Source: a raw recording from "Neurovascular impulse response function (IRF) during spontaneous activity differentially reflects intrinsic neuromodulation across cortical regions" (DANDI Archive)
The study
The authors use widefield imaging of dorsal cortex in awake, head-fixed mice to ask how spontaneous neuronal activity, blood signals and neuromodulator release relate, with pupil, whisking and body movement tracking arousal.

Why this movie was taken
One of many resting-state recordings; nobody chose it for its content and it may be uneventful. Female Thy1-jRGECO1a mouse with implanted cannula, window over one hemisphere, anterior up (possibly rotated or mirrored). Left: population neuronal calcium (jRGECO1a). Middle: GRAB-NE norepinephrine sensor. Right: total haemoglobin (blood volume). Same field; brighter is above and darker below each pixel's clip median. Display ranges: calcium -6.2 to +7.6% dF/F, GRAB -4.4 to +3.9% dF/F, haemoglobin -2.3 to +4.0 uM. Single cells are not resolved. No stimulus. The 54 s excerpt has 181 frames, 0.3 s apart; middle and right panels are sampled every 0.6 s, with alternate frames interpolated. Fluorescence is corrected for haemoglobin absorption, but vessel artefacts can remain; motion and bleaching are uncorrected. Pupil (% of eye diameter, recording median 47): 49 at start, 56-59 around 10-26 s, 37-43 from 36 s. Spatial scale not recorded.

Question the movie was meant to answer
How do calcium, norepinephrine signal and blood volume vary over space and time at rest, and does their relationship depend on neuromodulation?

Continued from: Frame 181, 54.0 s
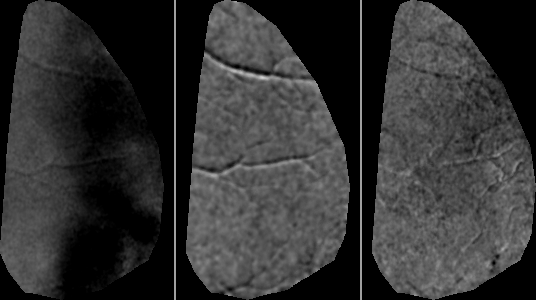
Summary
Cortical neurons, locus coeruleus norepinephrine input and blood vessels form a coupled system: activity dilates vessels after about a second, while norepinephrine can constrict them and alter excitability. At intermediate arousal, calcium waves crossed from lateral to medial cortex (0.6-1.2 and 2.4-3.9 s). Neurons then fell quiet together (4.2 s) as blood volume surged (4.8-5.4 s). As the pupil widened, GRAB-NE rose broadly (8.7-12.3 s), blood volume stayed mostly low, and neurons fired in shifting patches with central medial bursts at 9.9, 17.4, 23.1-23.4 and 31.5-33.6 s. Nearby tissue and vessels filled locally and briefly at 10.8, 18.6, 24.0 and 32.4-33.0 s. A posterior burst at 18.0 s was followed by posterior filling at 19.2 s and a wider refill by 20.7 s. With the pupil small after 36 s, shared swings returned, with blood surges at about 40.8, 49.2 and 51.6 s. At the end calcium fell below median throughout, most deeply in lateral and posterior cortex and least medially.

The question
Partly. Calcium varied within tenths of a second, in waves and local patches; blood volume varied over about 1-3 s and far more uniformly. Once the part shared with surrounding cortex is removed, central blood volume follows central calcium closely, with a lag of about 0.9 s (r = 0.81), so local coupling holds beneath large common swings. Whole-field blood volume instead ran opposite to calcium, and many surges were too broad for local coupling alone. Blood volume was mostly low when GRAB-NE was high (r = -0.72), and the large surges came at intermediate or low arousal, fitting norepinephrine-driven constriction. In one clip from another mouse with a norepinephrine-insensitive sensor, whole-field signal and blood volume were nearly unrelated (r = -0.09), so residual blood signal alone is a weaker explanation of the overall trend. Other work also finds that blood absorption contaminates fluorescence unevenly across cortex (PMC12119086), and some brief dips here remain suspect. One excerpt with a single arousal cycle cannot show that neuromodulation changes the relationship.

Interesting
1. Posterolateral neurons repeatedly fell deeply quiet beside an active focus (26.1, 41.7, 47.1, 53.4 s). The quiet zone most often occupied one spot, with a second site just anterior, and both were active at other times. This could be surround inhibition or post-burst adaptation. The pattern is clear, its cause uncertain. Map the areas, then image interneurons or silence them there.

2. An anteromedial patch was repeatedly low in GRAB-NE (0.0, 40.5, 44.4 s). Its level relative to the rest tracked blood volume inversely (r = -0.88), and the same patch appears in another recording of this mouse. A fixed local blood or sensor property therefore fits better than uneven release, and I am fairly confident of that. An adrenergic blocker with local axon imaging would test it.

3. Blood volume drained across the hemisphere within about 1.5 s (21.0-22.2, 40.8-42.6 s), too widely for local activity alone. Systemic pressure, breathing or synchronised arterial tone could be responsible. I am moderately sure of a shared component, though motion contributes at vessel edges. Record blood pressure, breathing and both hemispheres together.

